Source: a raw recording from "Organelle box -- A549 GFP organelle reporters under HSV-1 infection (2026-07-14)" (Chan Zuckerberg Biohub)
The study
Live A549 human lung adenocarcinoma cells, each well carrying one GFP-tagged organelle marker, were left uninfected or infected with mCherry-tagged herpes simplex virus 1 (HSV-1) at MOI 3 and imaged every 3 h on a spinning-disk confocal.

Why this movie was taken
It is one uninfected field (well A1) among 16 uninfected and 32 infected fields with this marker, a control for comparison with infected wells. It was not chosen for what it shows. Four panels of one field: top left, GFP-tagged NCLN (endoplasmic reticulum marker), the archive's maximum projection, which may not span the cells' whole depth; top right, label-free phase, one plane; bottom left, the virus's mCherry channel, one plane (no virus was added here); bottom right, Hoechst (DNA), one plane. Scale 0.351 µm per pixel. Seven frames, at 0, 3, 6, 9, 12, 15 and 18 h after virus was added to the infected wells; cells can move, divide or detach unseen between frames. Fluorescence is reduced in size, with gamma 0.7 and fixed contrast; the brightest parts can saturate. Bleaching, drift and focus are uncorrected.

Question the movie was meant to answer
Without infection, do the NCLN-GFP signal, cell shape and cover, nuclei and mCherry channel change over 18 h, and if so how?

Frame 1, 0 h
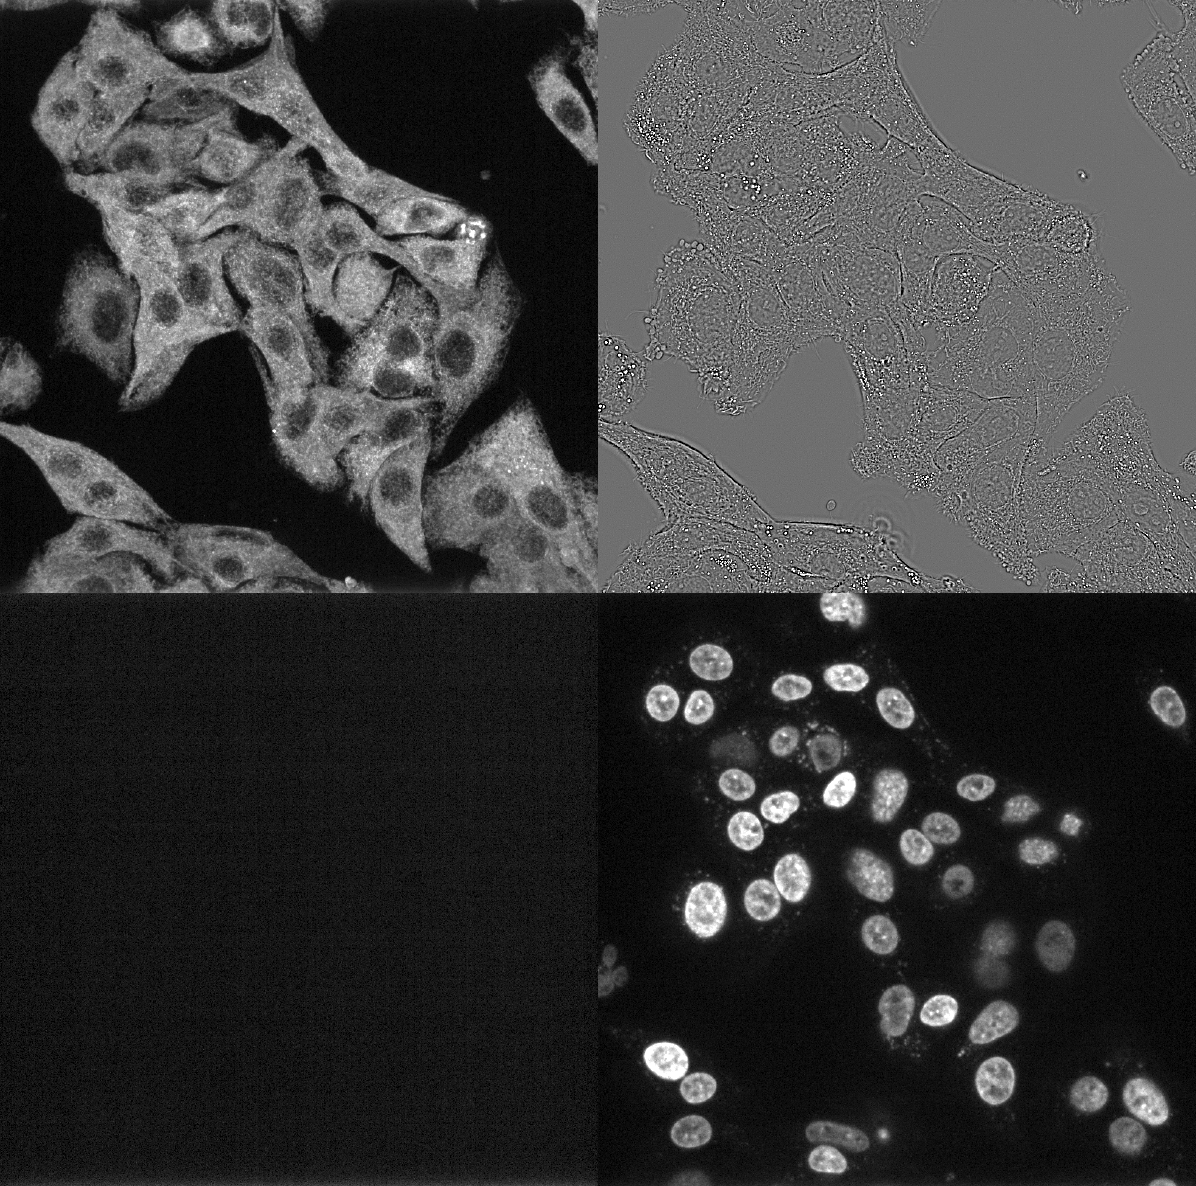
These A549 cells, an epithelial-like line derived from lung adenocarcinoma, carry GFP on nicalin (NCLN). From other work, this ER membrane protein partners with TMEM147 and NOMO beside the Sec61 translocon, helping to insert multi-spanning membrane proteins (PMC7505659). The marker therefore reports where ER lies and how much tagged protein it holds, not ER function directly. HSV-1 makes its glycoproteins in the ER and remodels host membranes and nuclei; this virus-free well shows what growth, movement and repeated imaging do on their own.

At the start, most cells look healthy. They are spread and joined into an irregular island with bare substrate around it, leaving room to migrate and divide. NCLN fills the cytoplasm as a fine, grainy mesh that thins toward the edges and leaves the nuclei dark, as expected for ER. One cell has two abutting, dim nuclear lobes with a brighter patch of NCLN beside them; it may be binucleate or have one deeply indented nucleus lying out of the focal plane. Most nuclei are smooth ovals with dark nucleoli; some of their brightness differences probably reflect the single focal plane. I see no clear mitosis. One rounded cell at the island's edge has coarse, bright NCLN clumps and a small, compact nucleus, so it is probably dying. The mCherry channel holds only background.

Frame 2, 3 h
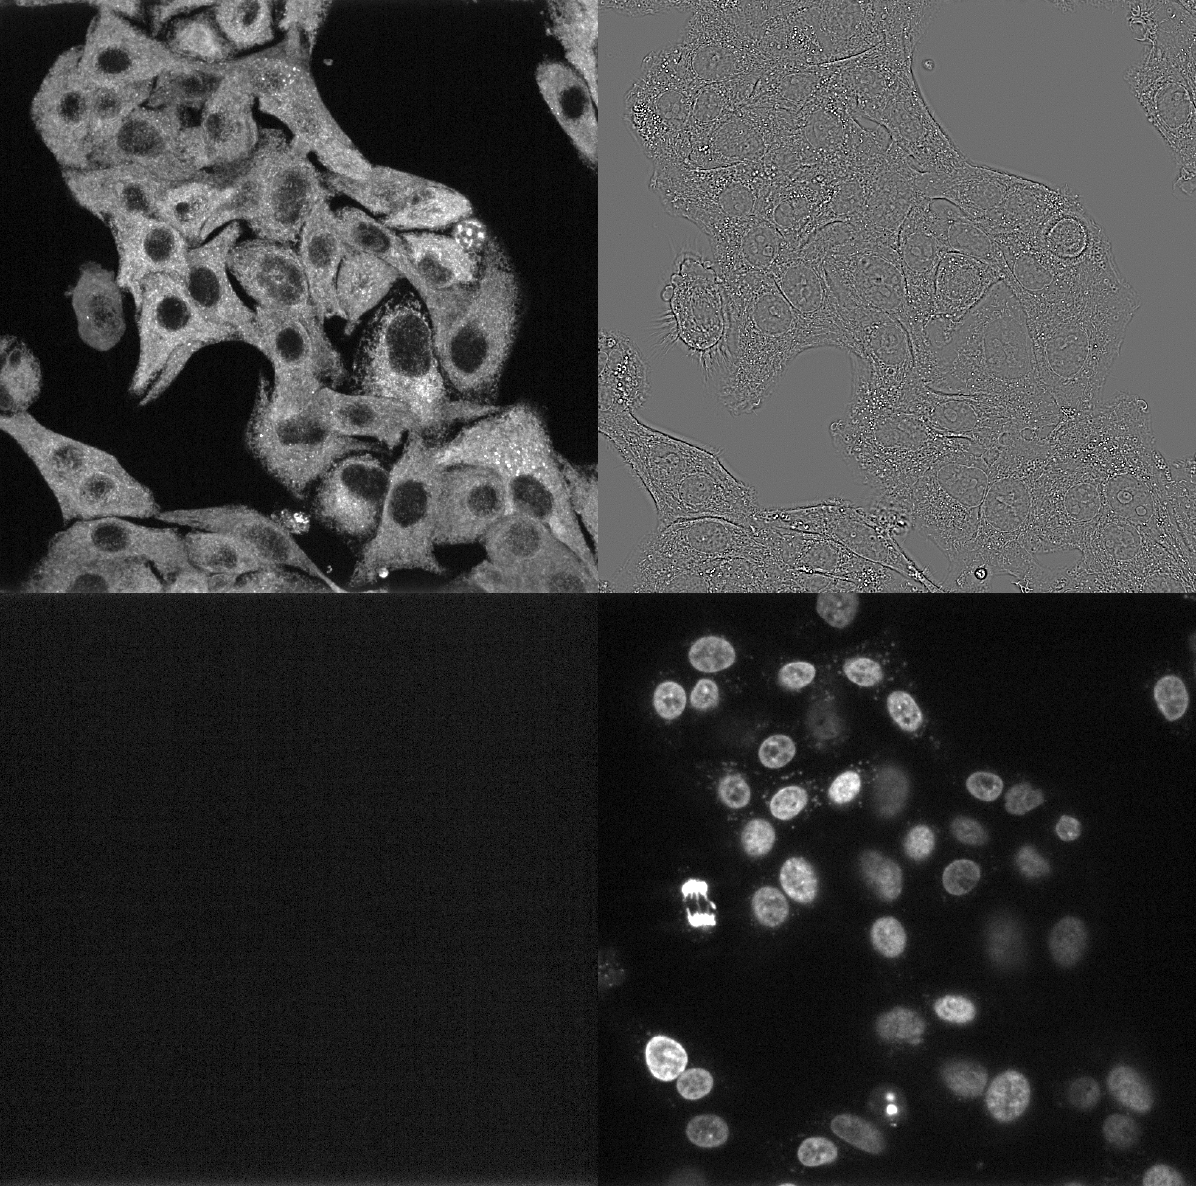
The population is proliferating: the large cell lying loosely against the island's outer edge, interphase at 0 h, is now in late anaphase or early telophase. Its DNA has condensed into two bright parallel masses, and thin strands still join them. These are probably chromatin bridges or lagging chromosomes, plausible in an aneuploid line like A549. The cell has rounded up and drawn away from its neighbours, leaving radiating retraction fibres that probably keep it anchored. Its NCLN is smoother and, close to the chromosomes, roughly a fifth dimmer than around the interphase nucleus at 0 h, consistent with ER moved off the chromosomes and reshaped by rounding.

Elsewhere, cells shift and change shape but the island persists. The bilobed nucleus of the large inner cell now looks like one oval, with NCLN heaped on one side, so a single indented nucleus is the likelier reading. The rounded cell with clumped NCLN remains compact. A separate dead-cell remnant, with two condensed DNA fragments and bright NCLN, lies over 100 µm away at the edge of the group below, close to where a small out-of-focus DNA speck floated at 0 h. The mCherry channel stays at background.

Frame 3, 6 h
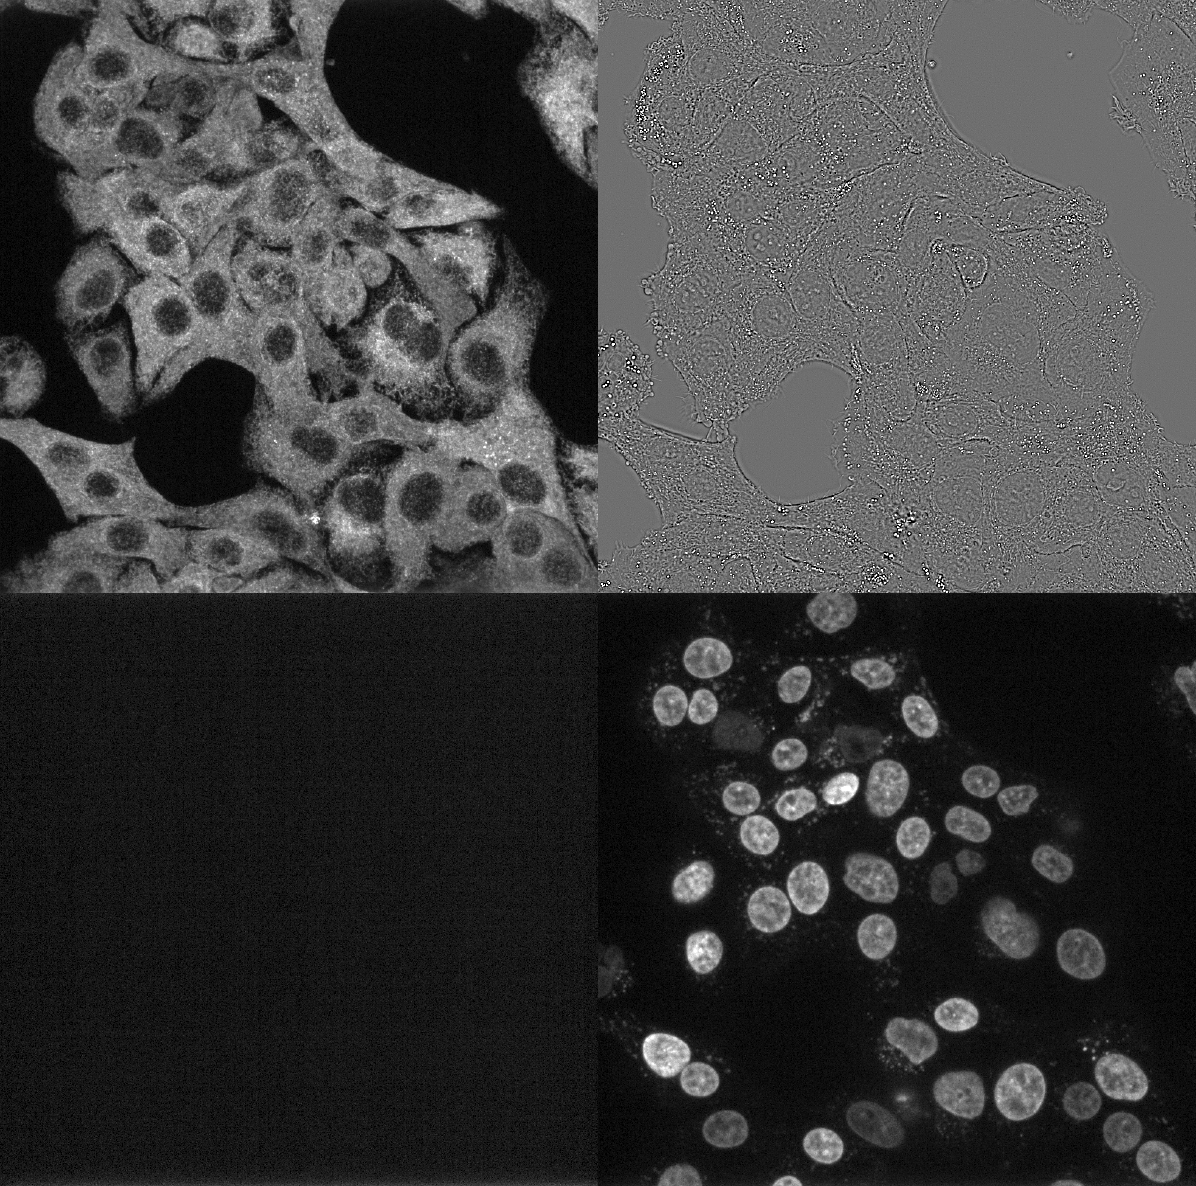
The dividing cell at the island's edge has completed mitosis: two separate daughters lie where it stood, each with one oval nucleus and decondensed chromatin. Both have flattened, reached back to the island and rebuilt a perinuclear NCLN mesh, so the dim, smooth ER at 3 h was temporary. No bridge is visible between their nuclei; the strands probably resolved, though fine threads or micronuclei could be missed. A second division may have occurred in the island's centre, where one nucleus of about 136 µm² in a rounded cell is replaced by two dim ones of about 108 and 68 µm² in adjoining compact cells. Both could instead be one damaged cell, or overlapping neighbours.

Spreading cells now join the island to the group below it, nearly enclosing the bare gap. The rounded cell with clumped NCLN has collapsed: its clumps have shrunk to a faint patch, and only a blurred trace of DNA remains above the focal plane or below it, so it has probably broken down in place. The dead remnant near the gap has shrunk to a bright NCLN speck. The large inner cell's nucleus is notched, as expected for one indented nucleus. Nuclei look sharper, probably from focus; mCherry stays at background.

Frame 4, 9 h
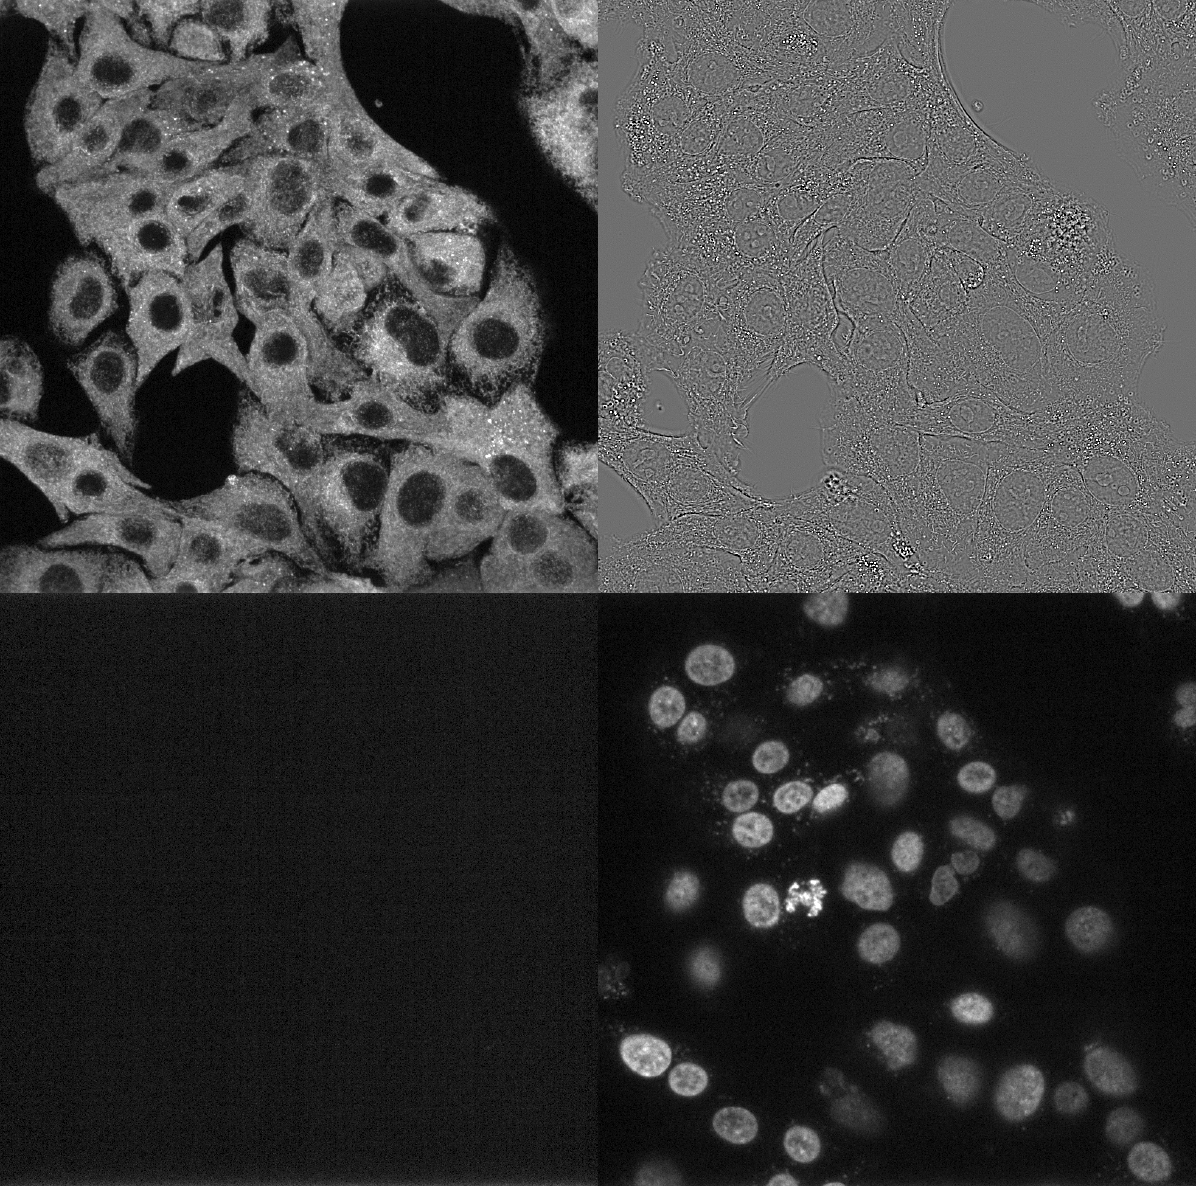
A second cell is now clearly in mitosis, so the uninfected population is still cycling. At the upper rim of the bare gap, a nucleus that was a smooth interphase oval at 6 h has become bright, clumped chromosomes in a ragged cluster with no metaphase plate, so the cell is probably in prometaphase. Its dark, NCLN-free oval has shrunk to small irregular gaps, consistent with nuclear envelope breakdown letting ER in around the chromosomes. The cell has narrowed and slits have opened against its neighbours, though pointed attachments remain, so rounding is partial.

The two small, dim nuclei in the island's centre are still paired, each in its own compact cell. The larger has not grown, but neither have the undoubted daughters of the 3 h division, so small size does not argue against a recent division here. At the far edge, a cell with brighter NCLN has drawn in beside a granular cluster that holds DNA specks and coarse NCLN. The cluster lies where the clumped, dying cell stood at 3 h, so it is most probably that cell's fragmented remains.

Elsewhere the NCLN mesh persists. Many nuclei look softer, probably from focus, and mCherry stays at background.

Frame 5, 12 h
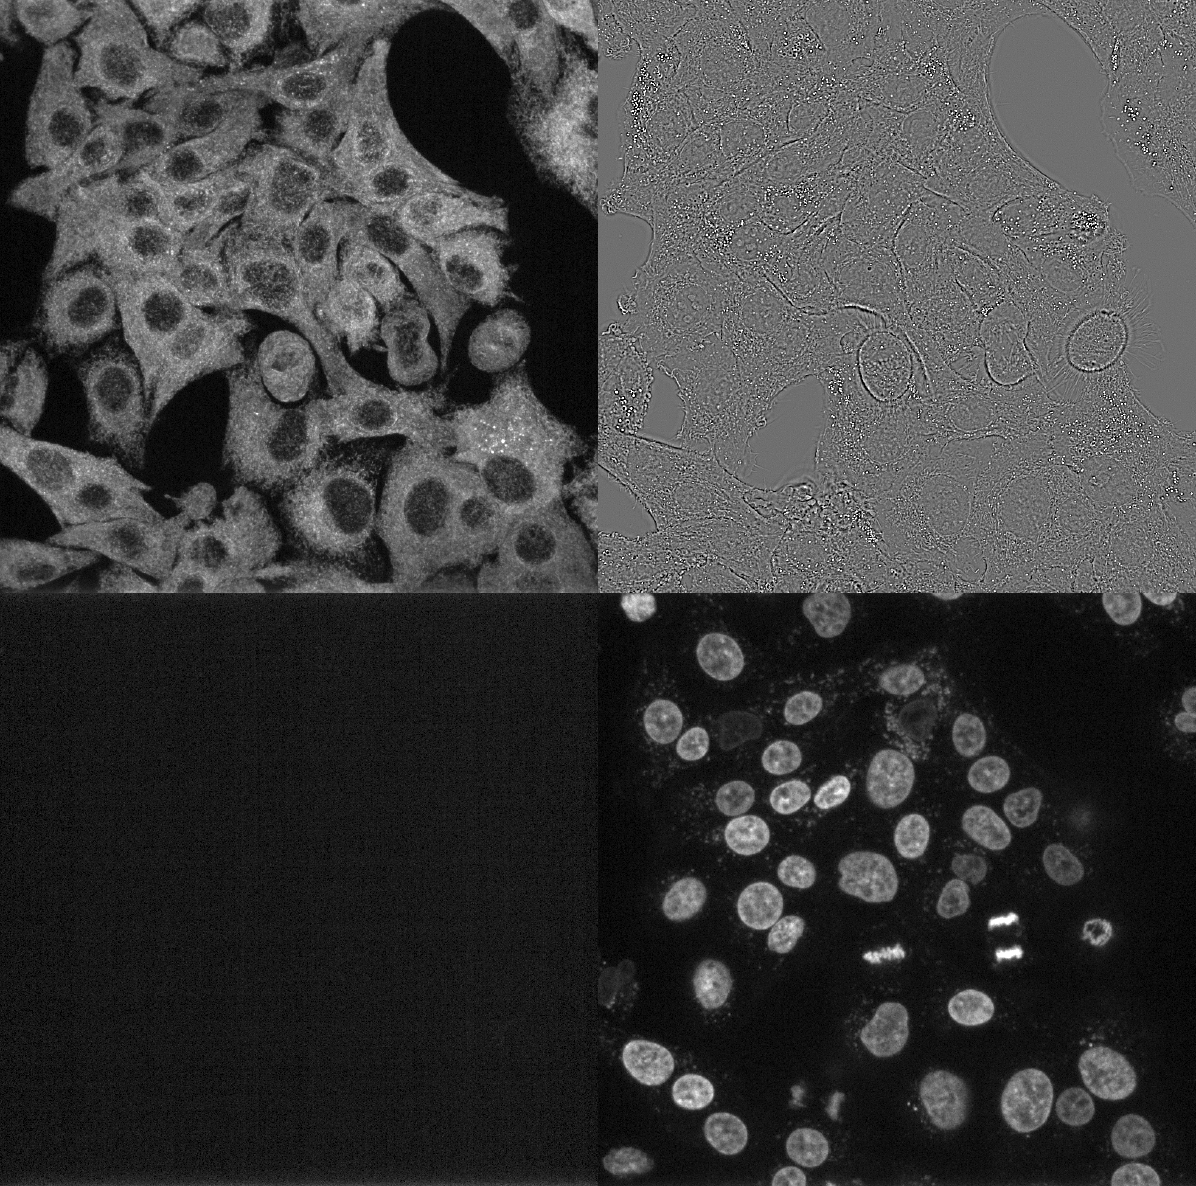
Cell division has become the main activity: three neighbouring cells along the lower and outer island are in mitosis at once. One has aligned its chromosomes in a metaphase plate. The outermost has a chromosome ring, probably prometaphase or metaphase seen end-on, with retraction fibres around its rounded body. The large cell with the notched nucleus is in anaphase, with two parallel chromosome masses and a narrowing waist that suggests early furrowing. Its lopsided NCLN heap has dispersed, so that ER is reorganised with the cell cycle, not lost. Such clustering could be chance in an unsynchronised population.

The 9 h prometaphase cell has divided: two smaller, decondensed nuclei flank its former position, amid rebuilt NCLN. Below the bare gap, where one dim interphase nucleus lay at 9 h, two parallel condensed DNA bars stand about 15 µm apart, one inside a small round body and the other in a ragged, blebbing one. This is probably a fourth division in late anaphase or telophase, lying partly out of focus beside dead-cell debris.

The far-edge cell has respread, so its contraction was reversible; it has also dimmed, but NCLN fell by about an eighth across the field, so that need not be specific to it. Sharper nuclei probably reflect focus; mCherry stays at background.

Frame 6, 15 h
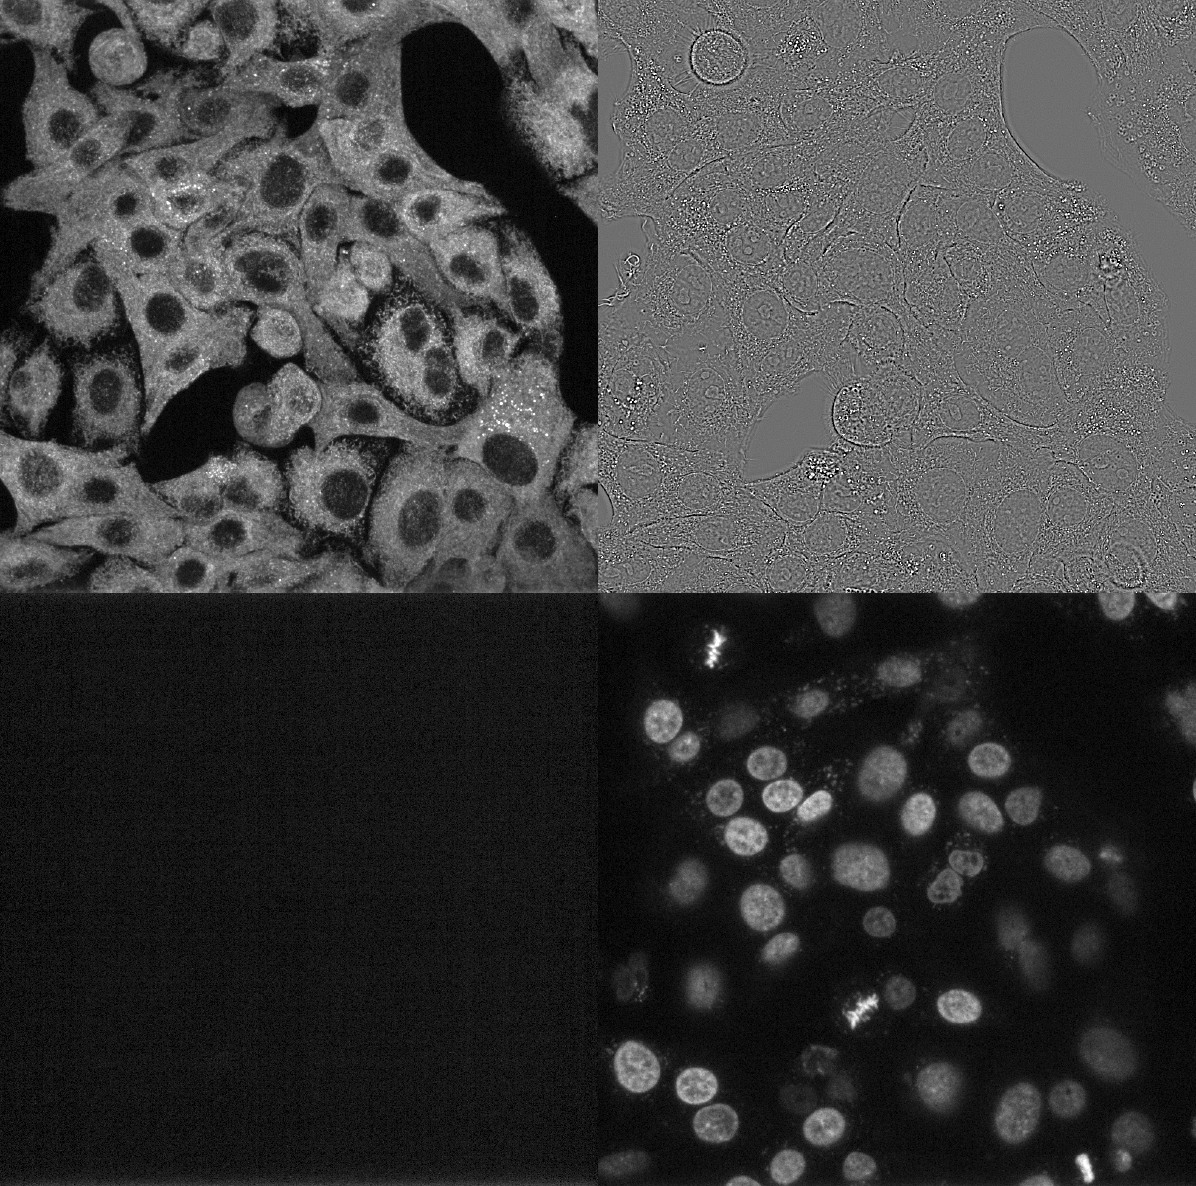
The mitotic burst is resolving while new divisions begin. The 12 h anaphase cell has flattened again, but its two nuclei, the lower one notched, share a single NCLN mesh, dense between them and lacy at the rim. I see no boundary, so its furrow probably regressed and left a binucleate cell; a thin boundary between daughters could be missed. The metaphase cell has probably given two small, still compact daughters by the bare gap. The outermost ring cell has probably divided too, since two small nuclei now lie in spread cells at that edge.

Beside the gap, a large interphase nucleus has become a ragged chromosome plate in a rounded cell. A second cell has rounded near the top with a plate, and a third plate lies at the lower edge.

The cell below the gap has completed its division: two dim interphase-like nuclei lie side by side with a dark seam in the NCLN between them, the kind of boundary missing from the binucleate cell. A cluster of granular debris with bright NCLN and a third, ragged DNA body sits against these daughters, probably a dead-cell remnant. NCLN puncta look brighter in a few cells, as they did at 3 and 9 h, each time with softer nuclei; focus is therefore the simplest cause. mCherry stays at background.

